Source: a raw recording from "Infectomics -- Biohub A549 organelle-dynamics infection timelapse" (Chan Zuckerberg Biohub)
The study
Live A549 human lung adenocarcinoma cells carrying fluorescent reporters are imaged in 3D over time on Mantis, a combined label-free and light-sheet microscope, to follow organelles with and without virus. With this marker there are 45 dengue fields (five wells) and 9 uninfected fields (one well, A2).

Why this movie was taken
It is one field of the collection, from well B3, dengue virus at MOI 5; it was not chosen for what it shows. Left: fluorescence, green = TOMM20 (mitochondria), magenta = pAL40, a viral infection reporter. From general knowledge, not the record, flavivirus sensors of this kind are anchored in the endoplasmic reticulum and move into the nucleus if cut by the viral protease. Right: label-free phase of the same field, one plane. 67 frames, 30 min apart, 4 to 37 h after infection (taking the archive's 'hours post perturbation' as the first frame); 0.227 µm per pixel. Fluorescence is a projection that may not span the cells' full depth, shown with gamma 0.7 and fixed contrast; the brightest parts can saturate. Bleaching, drift and focus are uncorrected. Fields of one well can overlap, so they are not independent replicates.

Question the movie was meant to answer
Over these hours, what happens, if anything, to the infection reporter, the mitochondria and the cells' appearance, and does it differ between cells?

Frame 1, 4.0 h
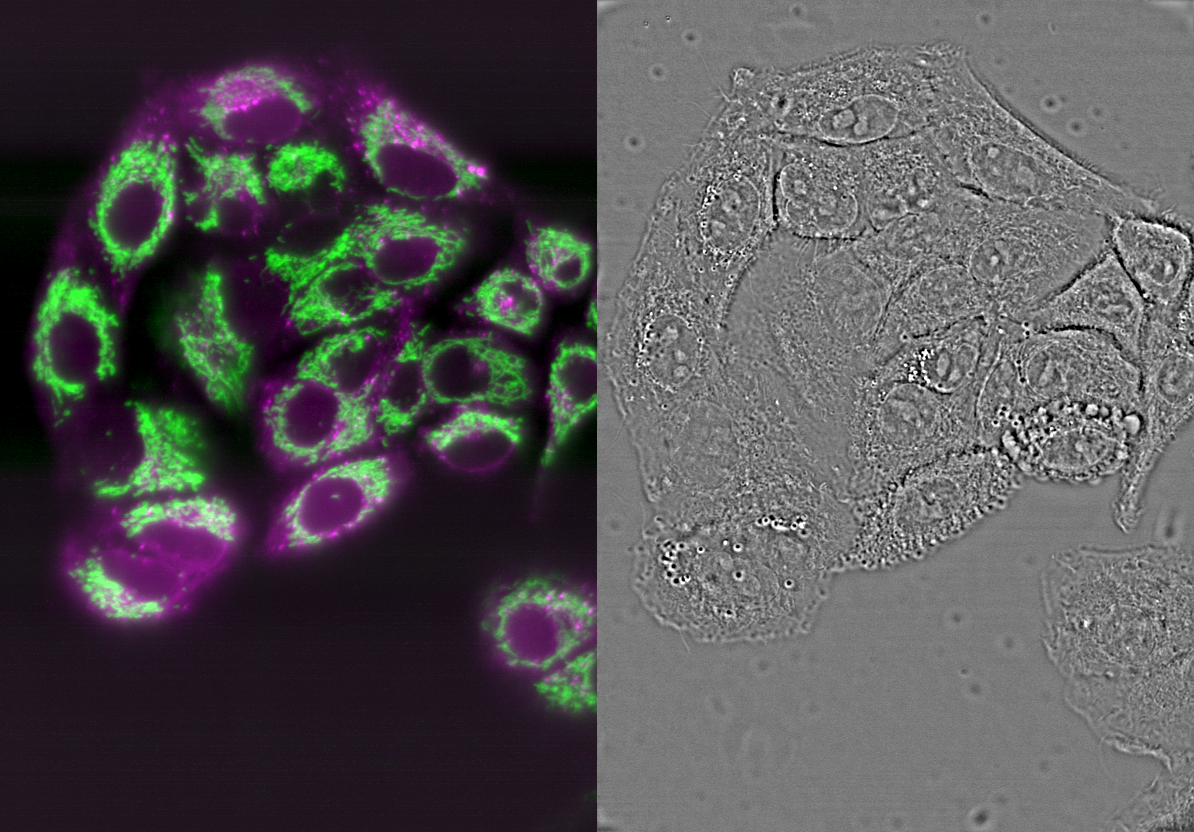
These A549 cells form an epithelial island, and at 4 h their mitochondria and nuclei look largely intact. TOMM20, a receptor of the outer-membrane protein import machinery, outlines threads and short tubules packed around the nuclei, a distribution that reflects ongoing fusion, fission and transport along microtubules. From other work, dengue enters by endocytosis, translates its genome at the endoplasmic reticulum (ER) and remodels those membranes for replication; its NS2B-NS3 protease cuts the viral polyprotein and some host proteins. Both mitochondrial elongation and impaired fusion with shorter mitochondria have been reported [PMC8540793, PMC4696832], so either is possible here.

If pAL40 works like similar sensors, protease cutting should shift it from ER to nucleus; one such sensor began to move about 8 h after dengue infection in another cell line [PMC9640912]. The reporter already differs between cells: some are dim, while those at the lower edge have brighter cytoplasm and diffuse signal over the nucleus. With little protease expected this early, that probably reflects uneven expression, uncut reporter above or below the nucleus, or leakage; it is a baseline, not proof of infection. Bright perinuclear puncta may be reporter in vesicles or aggregates.

In phase, most cells are spread, with clear nucleoli. A few hold refractile granules or vacuoles, and one lower-edge cell is ringed by bleb-like vesicles. That surface activity precedes any visible reporter switch, so it cannot be read as a consequence of it. Later nuclear gain must be judged within each cell.

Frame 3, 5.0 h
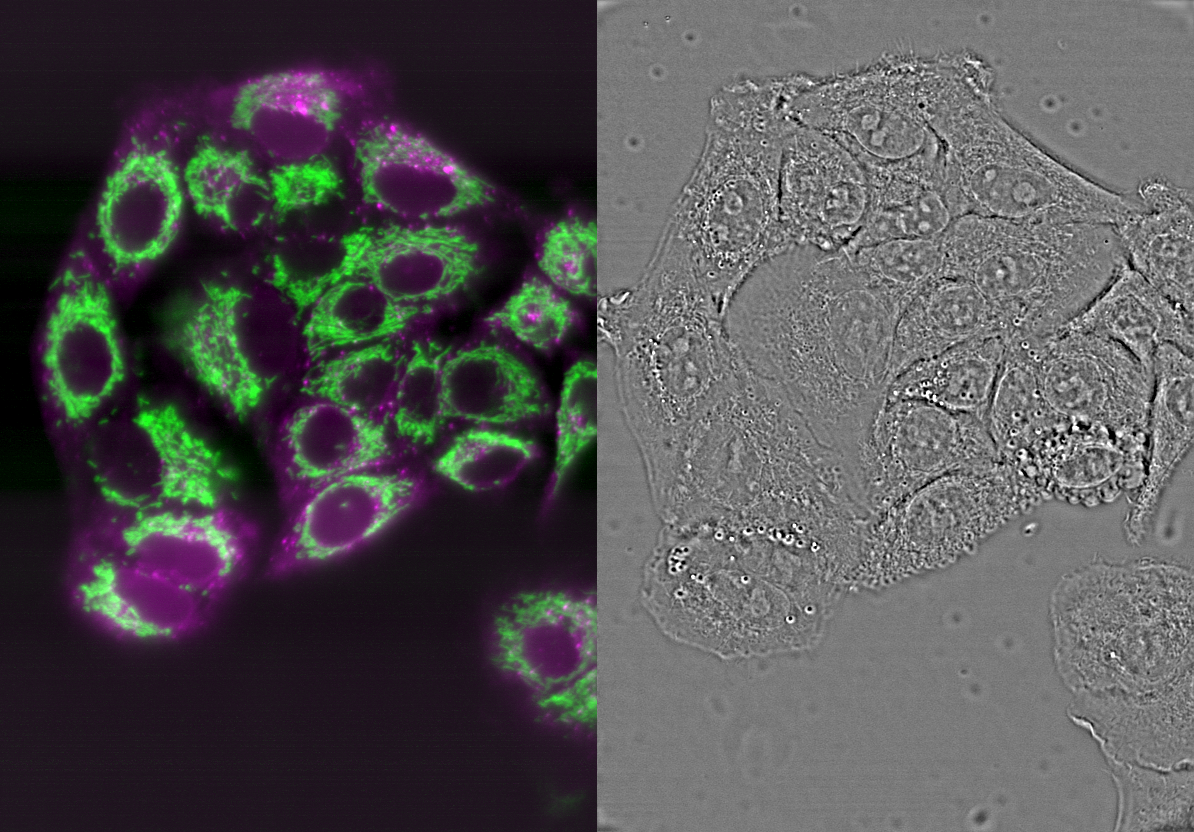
The island is still remodelling its edges and repositioning organelles, with no sign yet of a protease response. Cells at the upper margin throw up folded ruffles at 4.5 h that largely flatten by 5.0 h, when another appears on the left margin. Such short-lived folds are probably actin-driven membrane protrusions, which motile A549 cells also make without virus.

TOMM20 still marks threads and tubules. In the lower-edge cell bordered by vesicles, mitochondria that capped one side of the nucleus now nearly encircle it, probably through transport along microtubules or slight turning of the cell. It stays attached and its network is not collapsing, so its blebs do not signal rapid apoptosis.

The pAL40 puncta shift and cluster beside the nuclei in the upper cells, as moving vesicles or aggregates might. No nucleus shows a clear, sustained reporter gain: even in the brightest lower-left cells the nuclei stay no brighter than the surrounding cytoplasm. That fits little protease activity but does not show which cells are infected.

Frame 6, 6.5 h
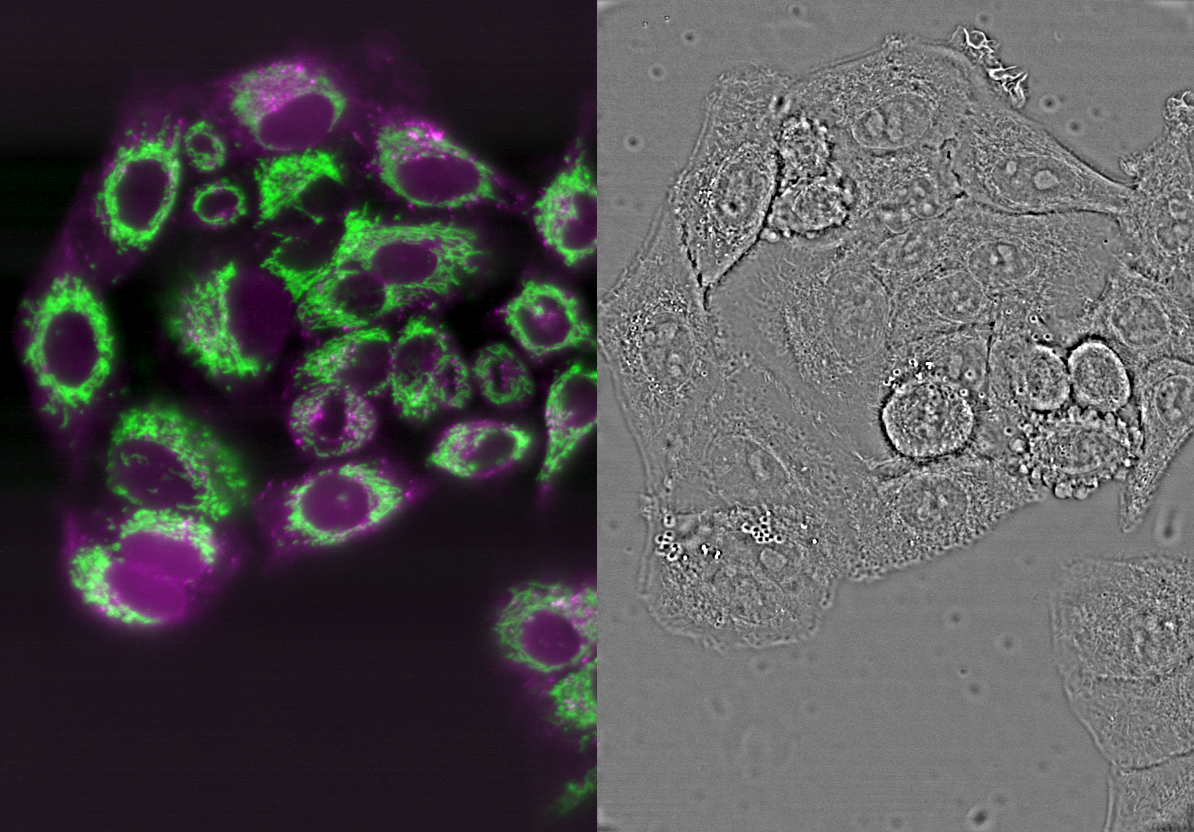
The island is proliferating: two cells complete division and a third enters mitosis. The upper-left cell draws in by 5.5 h, is a refractile sphere at 6.0 h and is two small, blebbing daughters by 6.5 h. A cell beside the persistently blebbing one rounds up and splits just as fast, while another central cell rounds at 6.5 h. This rounding probably reflects loosened adhesions and cortical actomyosin tension, with blebs common at mitotic exit. Dengue at this dose has therefore not blocked division in these cells by 6.5 h, though their infection status is unknown.

TOMM20 shows mitochondria dispersing through the rounded cells around a dark central zone, probably the chromosomes and spindle, then being shared between daughters. This is mitotic partitioning, not virus-induced fragmentation.

The daughters' nuclei show no clear pAL40 gain. A first hint of gain comes instead from a non-dividing cell: the large central-left nucleus, dimmer than its cytoplasm and steady until 5.5 h, is about 1.6 times its 4.0 h level by 6.5 h. It is small enough that focus or overlying ER could still explain it. The blebbing cell remains attached, its mitochondrial network intact.

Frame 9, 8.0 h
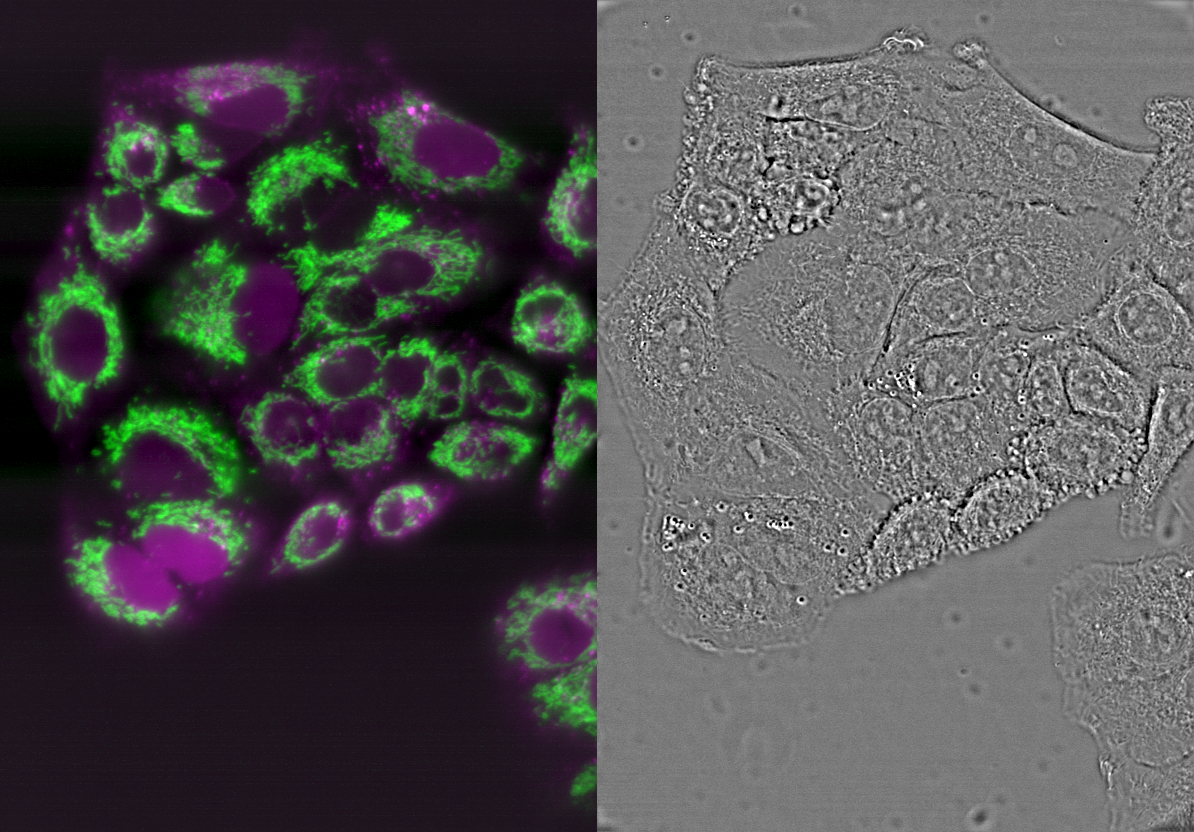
The island keeps dividing: the cell that was rounded at 6.5 h has split by 7.0 h, an upper-left cell rounds at 7.0 h and splits by 7.5 h, and a lower-edge cell rounds at 7.5 h and is two daughters by 8.0 h. Each still finishes within about an hour, so the division machinery in these cells is working, whether or not virus has entered them. The older daughters flatten as adhesions re-form, and TOMM20 again outlines threads around their nuclei. The pAL40 clusters in the 7.0 h daughters fade within an hour, probably as ER and vesicles disperse after mitosis.

Several large, non-dividing cells differ. At the lower left, two closely apposed nuclei, each with its own mitochondrial crescent and so probably two adjoining cells, turn from no brighter than their cytoplasm at 6.5 h to about twice as bright by 8.0 h. The central-left nucleus stays dimmer in absolute terms but changes more, reaching about three times its 4.0 h level and overtaking its cytoplasm at about 7.0 h; the upper-right nucleus also begins to fill. Mitosis cannot explain these gains. Loss of perinuclear signal as nuclei fill favours redistribution over focus, so this could be early release of reporter by the viral protease, but it must persist to count.

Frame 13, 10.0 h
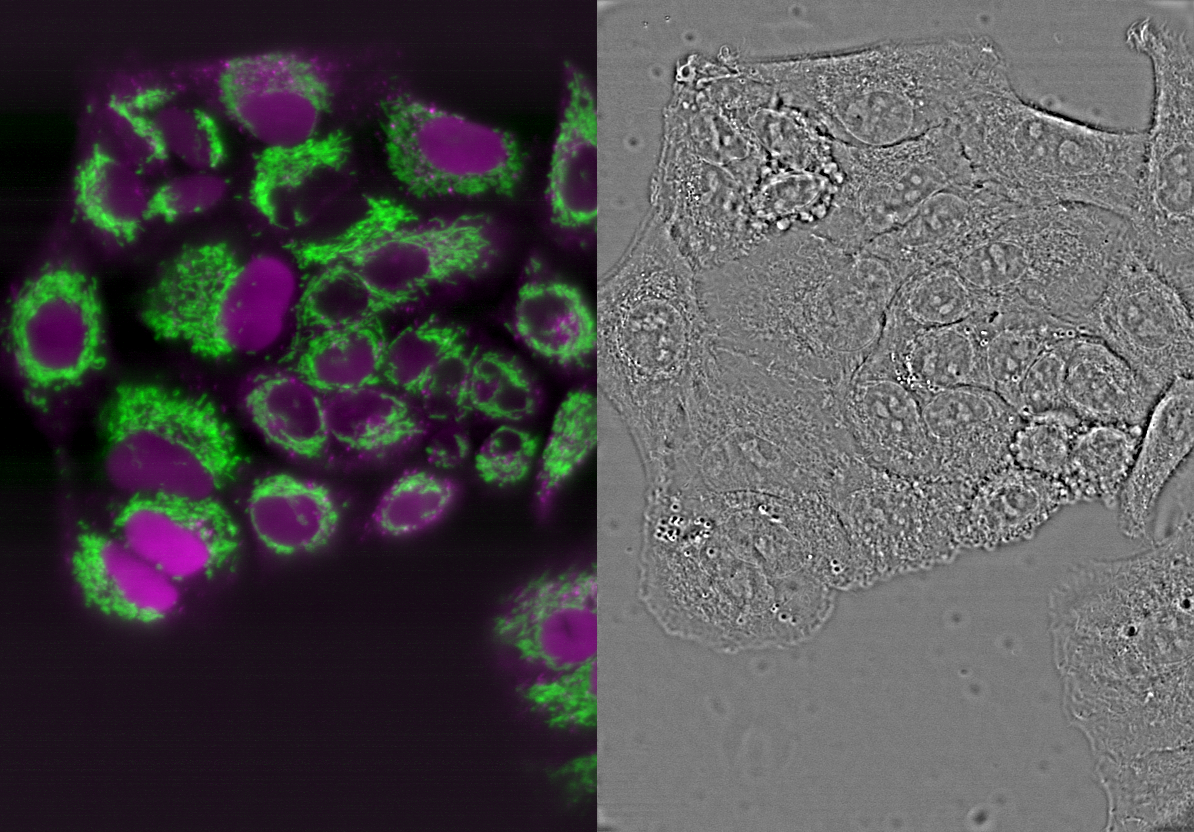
Reporter redistribution now looks sustained in a subset of cells, making early viral protease activity more plausible. In the two adjoining lower-left cells, pAL40 stays strong and brightens further in both nuclei, now clearly separated by a thin gap, while their cytoplasm dims. The central-left nucleus brightens progressively through 10.0 h, as do the upper-right nucleus and the one above the lower-left pair. None of these cells divides, so mitotic envelope breakdown cannot explain the gain. Reporter cut from the ER and imported would fit, but rising expression or leakage could contribute. Many smaller neighbours stay dim, perhaps because infection is uneven or they carry less reporter.

The brightening cells keep dense TOMM20 networks, so this nuclear gain precedes any visible mitochondrial collapse. Division also continues, and the lower-edge cell ringed by vesicles since 4.0 h is among those dividing: its blebs recede by 8.5–9.0 h, it is spherical at 9.5 h and it is two blebbing daughters by 10.0 h. Its long blebbing was therefore compatible with healthy cycling. One lower-edge daughter from the 8.0 h division spreads out, while the upper-left pair born by 6.5 h still blebs some 3.5 h after dividing, probably re-adhering slowly.

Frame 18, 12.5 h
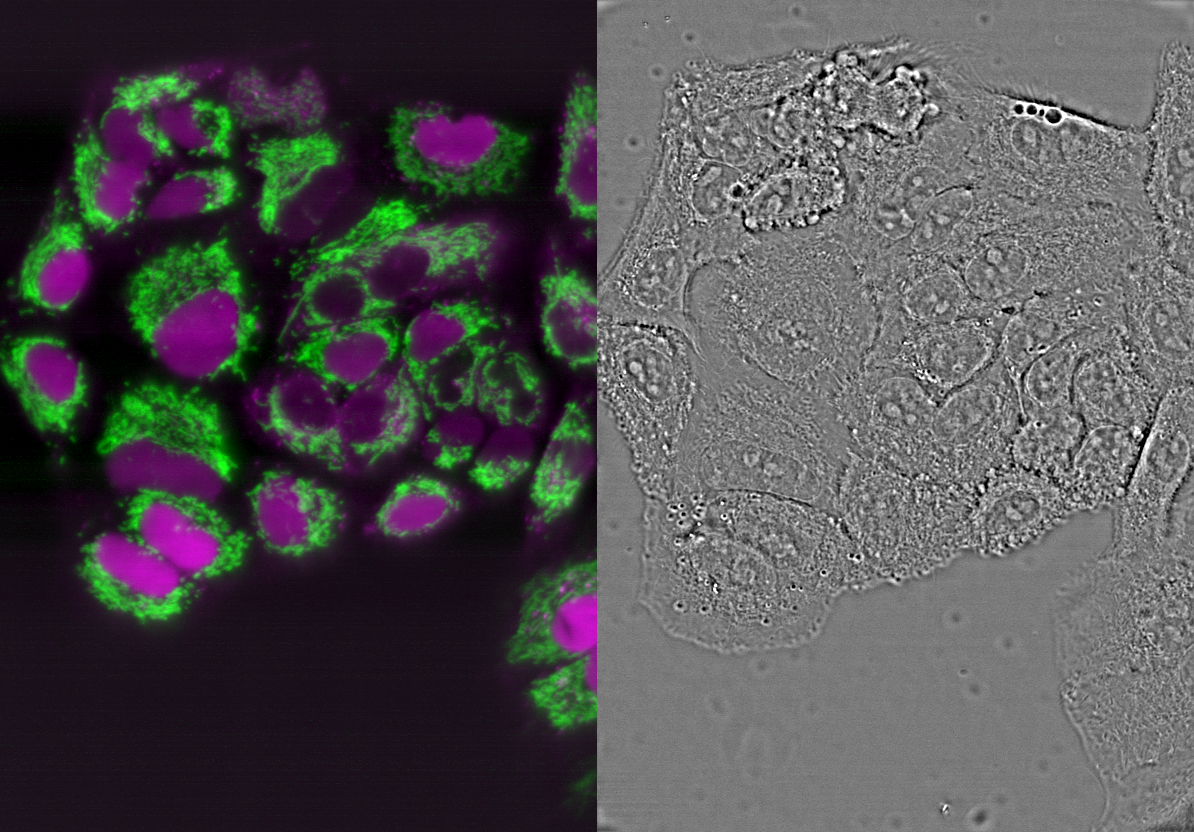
Nuclear pAL40 is spreading cell by cell, and mitosis now shows that this pool can be released and re-imported. The left-margin cell loses its nuclear signal by 10.5 h, is two daughters at 11.0 h, and both refill their nuclei by 11.5 h, continuing to brighten through 12.5 h. The upper-margin cell's bright nucleus likewise empties into the cytoplasm by 12.0 h, and by 12.5 h it is a blebbing dumbbell, apparently in cytokinesis. This fits a soluble reporter freed by envelope breakdown, then imported, as protease-cut sensor should be. Leakage of uncut reporter during mitosis is an unlikely source, because in uninfected fields of the same experiment dividing cells give daughters whose nuclei stay dark.

Several smaller central and lower-edge nuclei gain signal while immediate neighbours stay dim, so uniform focus drift is unlikely; infection timing or expression may differ. Distinct reporter-filled nuclei roughly double between 10.0 and 12.5 h, whereas the uninfected fields show no such rise. If the reporter marks infection, these cells can still divide. TOMM20 networks remain dense. The upper-right bright nucleus becomes indented as refractile vacuoles appear alongside, perhaps pressing on it.

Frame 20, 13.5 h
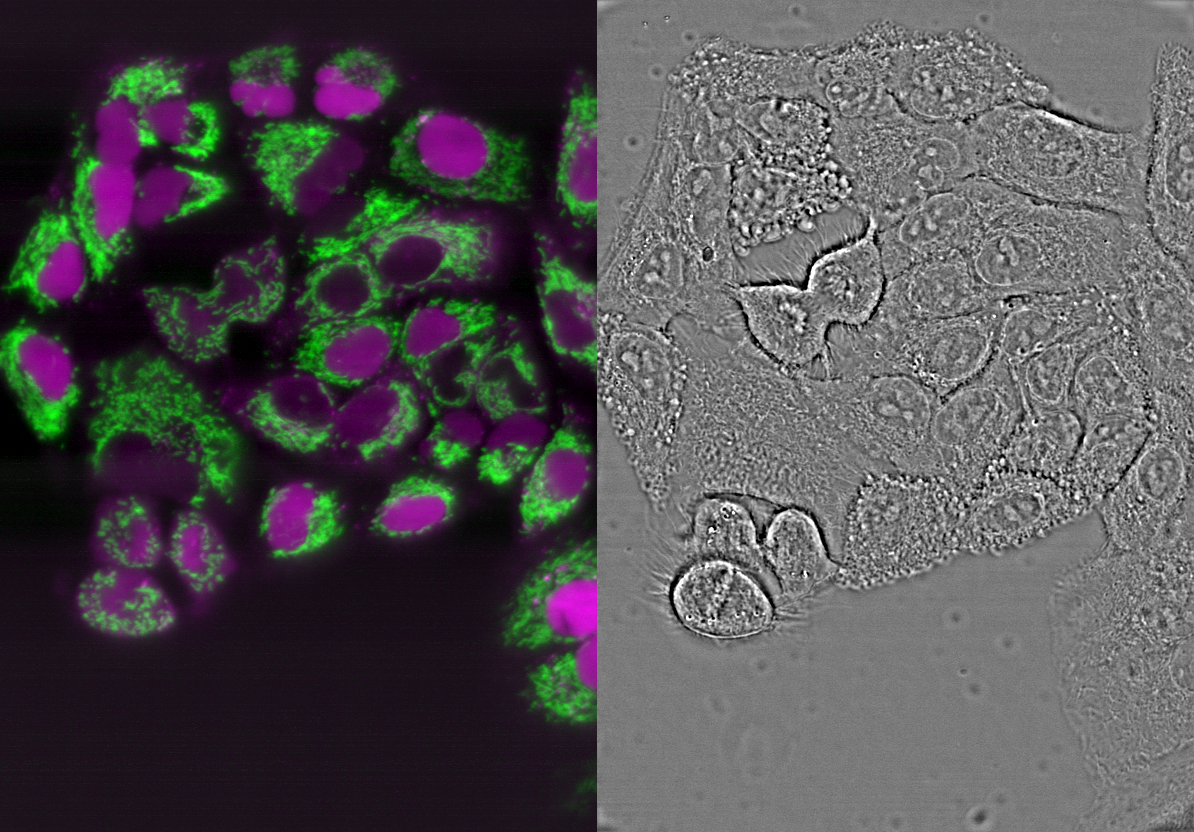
Nuclear pAL40 keeps behaving as a soluble pool that mitosis releases and daughters recapture. The large central-left cell empties its bright nucleus by 13.0 h and is a dumbbell in cytokinesis at 13.5 h, with retraction fibres holding its edges. The lower-left pair divide out of step, confirming that they are separate cells: at 13.0 h only one nucleus has emptied, and by 13.5 h that cell is two daughters beginning to refill while its neighbour is a sphere with a band that is probably the metaphase plate. The cell above them has just lost its nuclear signal, probably through envelope breakdown.

The upper-margin daughters refilled by 13.0 h and brighten as they spread. High nuclear reporter is therefore compatible with division, though accumulation before mitosis may add to any protease effect.

TOMM20 breaks into short, scattered pieces only in these dividing cells, fitting mitotic fission; their neighbours keep dense networks. The upper-right nucleus rounds out as its adjacent vacuoles disappear, so that deformation was reversible.

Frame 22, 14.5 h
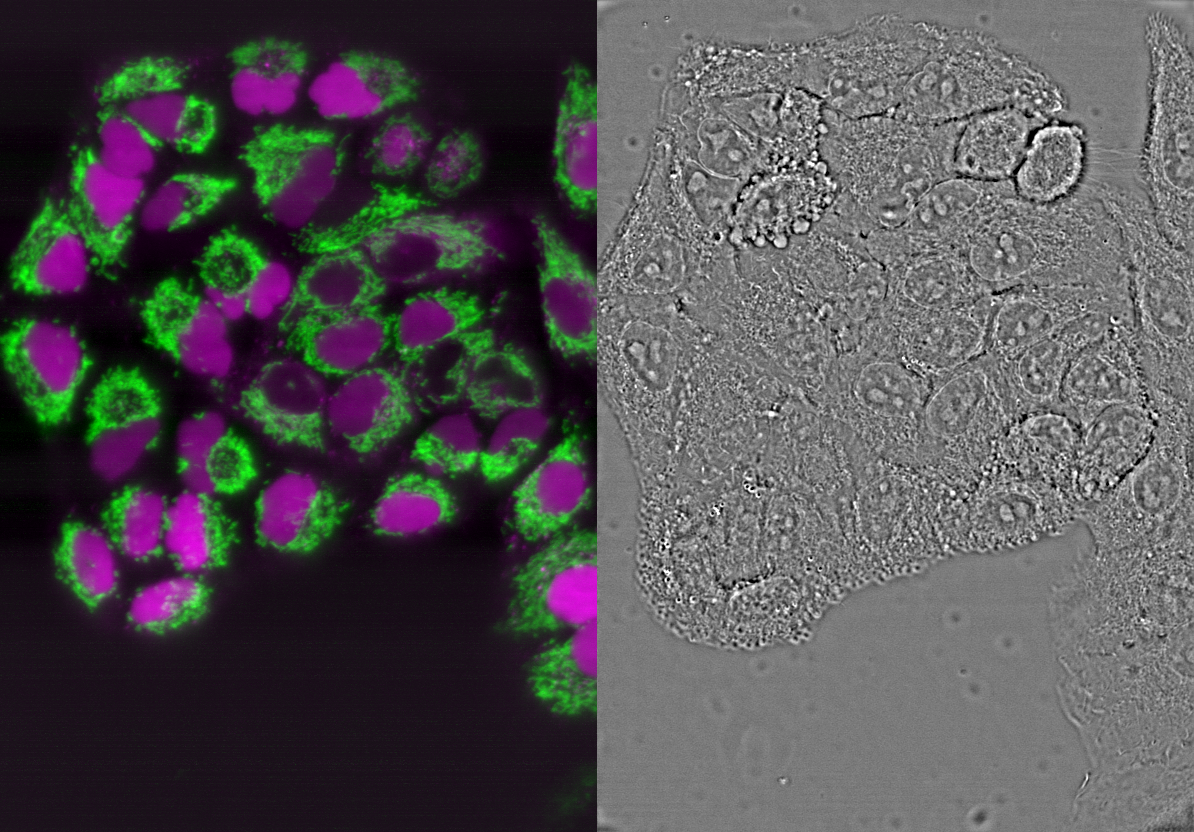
Four divisions finish or run in full, and the same cycle repeats: reporter leaves at mitosis and returns as nuclei re-form. The central-left dumbbell's daughters have bright nuclei by 14.0 h; the cell above the lower-left group is itself a necked dumbbell at that point, its daughters separate and refilling by 14.5 h. The metaphase sphere has also divided and refilled. The upper-right cell, with a bright nucleus at 13.5 h, is a sphere with dispersed pAL40 at 14.0 h and two rounded daughters at 14.5 h, one already refilling. Refilling within about 30 min points to active import of a soluble pool, but does not show that protease made it.

Mitosis-associated mitochondrial fragmentation reverses: short TOMM20 pieces become dense rings beside daughter nuclei, probably gathered around the centrosome as microtubules re-form. Several of those nuclei are lobed, which may be normal early-G1 reshaping or imperfect chromosome gathering. The lower-left daughters flatten quickly. Some central neighbours stay dim with intact mitochondria, so cells still differ.

